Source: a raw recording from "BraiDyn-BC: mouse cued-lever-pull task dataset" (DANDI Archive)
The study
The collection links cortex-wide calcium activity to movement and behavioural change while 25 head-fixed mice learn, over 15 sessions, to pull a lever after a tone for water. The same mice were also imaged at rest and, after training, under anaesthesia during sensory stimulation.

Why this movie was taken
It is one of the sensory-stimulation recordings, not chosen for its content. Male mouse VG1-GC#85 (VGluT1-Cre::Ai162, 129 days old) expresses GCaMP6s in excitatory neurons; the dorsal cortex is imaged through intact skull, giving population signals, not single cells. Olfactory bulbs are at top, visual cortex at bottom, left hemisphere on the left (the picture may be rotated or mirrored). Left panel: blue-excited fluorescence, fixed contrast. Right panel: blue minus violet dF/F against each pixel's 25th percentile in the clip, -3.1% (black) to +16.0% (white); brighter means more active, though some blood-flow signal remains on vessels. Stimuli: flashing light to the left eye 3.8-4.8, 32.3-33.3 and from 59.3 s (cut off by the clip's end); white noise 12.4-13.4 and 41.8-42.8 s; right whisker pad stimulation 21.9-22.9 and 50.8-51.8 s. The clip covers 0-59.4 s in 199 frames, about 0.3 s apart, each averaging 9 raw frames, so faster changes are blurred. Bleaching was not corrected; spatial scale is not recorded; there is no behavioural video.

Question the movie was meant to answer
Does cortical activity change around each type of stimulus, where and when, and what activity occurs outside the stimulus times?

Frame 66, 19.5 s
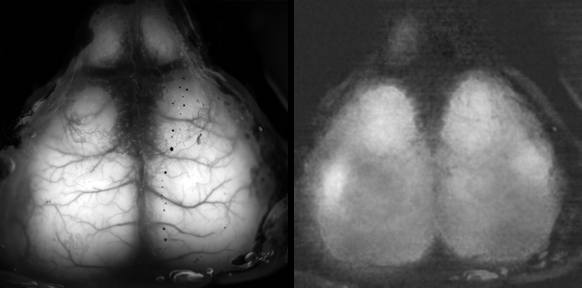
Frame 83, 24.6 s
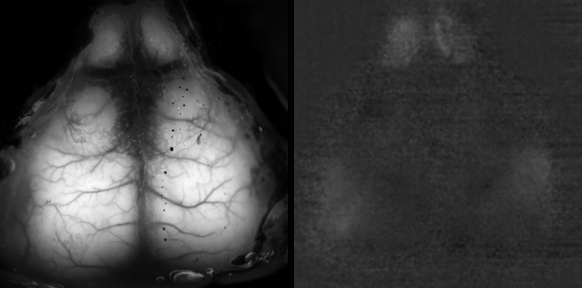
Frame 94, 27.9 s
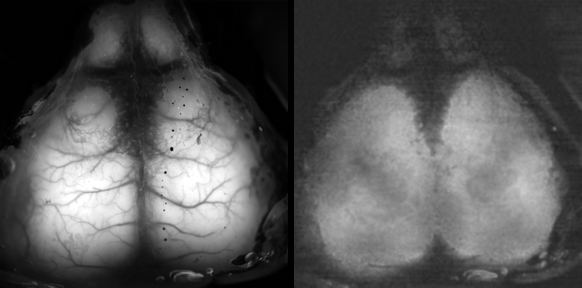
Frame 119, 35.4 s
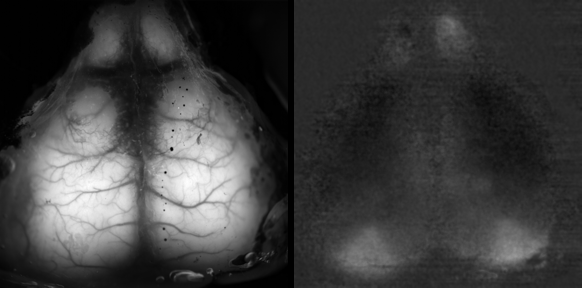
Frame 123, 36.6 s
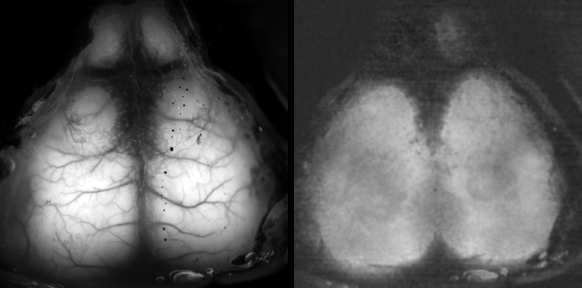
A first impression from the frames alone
The same small parietal spots recur before several waves, and each lies beside rather than exactly on the zone that stays weak. Seen: a focal right spot appears at what looks like the same place at 18.6 s, faintly inside the visual tail at 35.4 s, and faintly at 47.4 s. Waves follow at 18.9, 36.0 and 48.0 s. A faint left spot is present at 50.7 s, just before the 51.0 s surge, and similar left spots appear at 55.8-57.6 s (no wave follows) and 59.4 s. By eye the spots sit slightly medial (right) or posteromedial (left) to the centre of the weakly recruited cores seen at 7.5, 8.4, 21.9 and 51.0 s, although they overlap. Inference: there may be a fixed early-firing site next to a separate weakly recruited area. That differs from the notes' idea that one group of neurons fires early and then adapts. The left failures argue against a sufficient trigger.

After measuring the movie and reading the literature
Fixed parietal spots flicker between slow waves
In one minute of recording from one anaesthetised mouse, a small mirror-image pair of parietal patches repeatedly lit up in the quiet gaps between 15 brain-wide slow waves, beside an area those waves usually recruited weakly, but the patches did not reliably come first or predict a wave.

What failed or could not be done comes first. In four other movies parietal foci were no more frequent than their area predicts, and the neighbouring weak core was not found in two other anaesthetised mice. Nothing was registered to an atlas, perturbed or timed at raw rate.

In this clip the observation stands. The cortex alternates between quiet and 15 brain-wide waves. In the gaps a medial parietal patch, or its mirror, lit up in nine evaluable events. Positions repeat within a few pixels, near (185,186) right and (182,95) left; the bilateral event at 26 s is slightly displaced. Contrast is 4-7 times the quiet spatial variation. The reader missed the events at 2.4 and 26 s.

The processing is unlikely to have made the spots. They are visible before my filter and in the blue channel alone in 5 of 5 tests. Averaging nine raw frames does matter for order: a lead shorter than 0.3 s would be hidden. One minute is also a short excerpt.

The spatial offset largely holds here. The mean weak core is 41 px (14-50) from the right spot and 29 px (27-36) from the left, and was weaker than the spot in 11/15 and 14/15 waves. It is not fixed: in the 3.3 s wave the weakest tissue was at the spots, and nearly so at 29.4 s. Adaptation in some waves remains possible; correlations are negative but unclear.

The early-firing inference is not shown. Seven of nine events were followed by a wave within 1.2 s, against 56% for any quiet frame (p=0.16). Seven of 15 waves had a preceding spot, against 5.2 expected. The spots were in the earliest tenth at onset in one wave of 15; a frontal-lateral site was in nine. Just before onset they ranked high in 5/15, but also in 25/61 other quiet frames. Against my reading: the 36.0 s wave starts at the spots, right-side contrast just before onset exceeded all shifted data, and in one other mouse a post hoc site was early in 11/27 onsets against 10/53 quiet frames.

I read the spots as spontaneous activity of a parietal or somatosensory subregion; area and cause are inferred. The source passages read do not describe it. The nearest opened paper, PMC7026117, reports spontaneous regional somatosensory motifs under anaesthesia and in wakefulness. What remains new is the offset between spots and weak zone in one clip, which is modest. A possibly closer cited paper, Kuroki 2018, could not be opened.

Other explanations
(1) Fixed early site helping to start waves. For: 36.0 s wave; right pre-onset contrast; 7/9 events followed; rec_16131012 11/27. Against: 1/15 onsets, 7/15 versus 5.2 expected, no pre-onset excess (5/15 vs 25/61), failures at 54.3 and 56.7 s, half-max latency at spots near the cortical median (-0.01, -0.02 s) and later than at the cores (-0.11, -0.07 s). About 15%; could hold for a minority of waves.
(2) Same tissue fires early, then adapts and forms the weak core. For: in the 3.3 s wave the minimum lies on both spots, (187,190) and (190,94); 29.4 s is similar; rho with amplitude gained -0.28 right, -0.50 left. Against: neither rho is clear at n=15; peak amplitude rho 0.19 and 0.03; the left spot was weak before 3.3 s and neither spot clearly fired on the right before 29.4 s; mean cores lie 29-41 px away. About 15% as a partial contributor (can coexist with the main reading).
(3) Blood flow, vessel or subtraction artefact: present in blue alone in 5/5 tests, but the violet channel was unavailable. About 3%.
(4) Noise or filter effect: spots are visible without the filter. About 2%.
(5) Uneven decay of the previous wave: contrast rises anew at 2.4, 18.6, 47.7 and 56.4 s. About 3%.

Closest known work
Nearest opened: PMC7026117 (passages). Voltage imaging in mice defines spontaneous regional forelimb, hindlimb and whisker motifs under isoflurane and in quiet wakefulness. Same: regional spontaneous somatosensory events. Differs: evoked templates, no timing against slow waves, no weak core.
PMC7835516 (passages): rat isoflurane bursts start at a variable focus, later waves may stay local, hemispheres mirror. Differs: no fixed site, burst suppression.
PMC9722264 (passages): mouse calcium slow waves mostly anterior to posterior, with refractory period. Agrees with mostly frontal onsets; no parietal spots in passages read.
PMC5401891 (passages): recurrent voltage-wave motifs and a local-to-global continuum. Differs: classifies large waves.
PMC10011502 (passages): propagation modes under ketamine/xylazine.
Not opened: Kuroki 2018 Cell Rep (source ref 32, excitatory hubs and slow waves in association cortex; title only, not found) could be closer; Vanni & Murphy 2014 (PMC6608481, unavailable).
Left as new: only the description, in one clip, of inter-wave parietal spots offset from the weakly recruited zone.

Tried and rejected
Broad-DoG core search hit mask edge and midline; replaced by relative peak amplitude in an eroded mask with bootstrap, still wide on the right (y 144-183, reaching almost to the spot row). My earlier "repeats in 4 of 4" was narrowed: a check shows no enrichment above area expectation. The earlier "strongest input before 3/15 waves" was dropped as evidence of lead, since 12/61 other quiet frames do the same. Wave detection in rec_16131012 (27 onsets, scaled threshold) is less certain because its activity is irregular. A check failed on a syntax error and was rerun as a check. Kuroki not found.

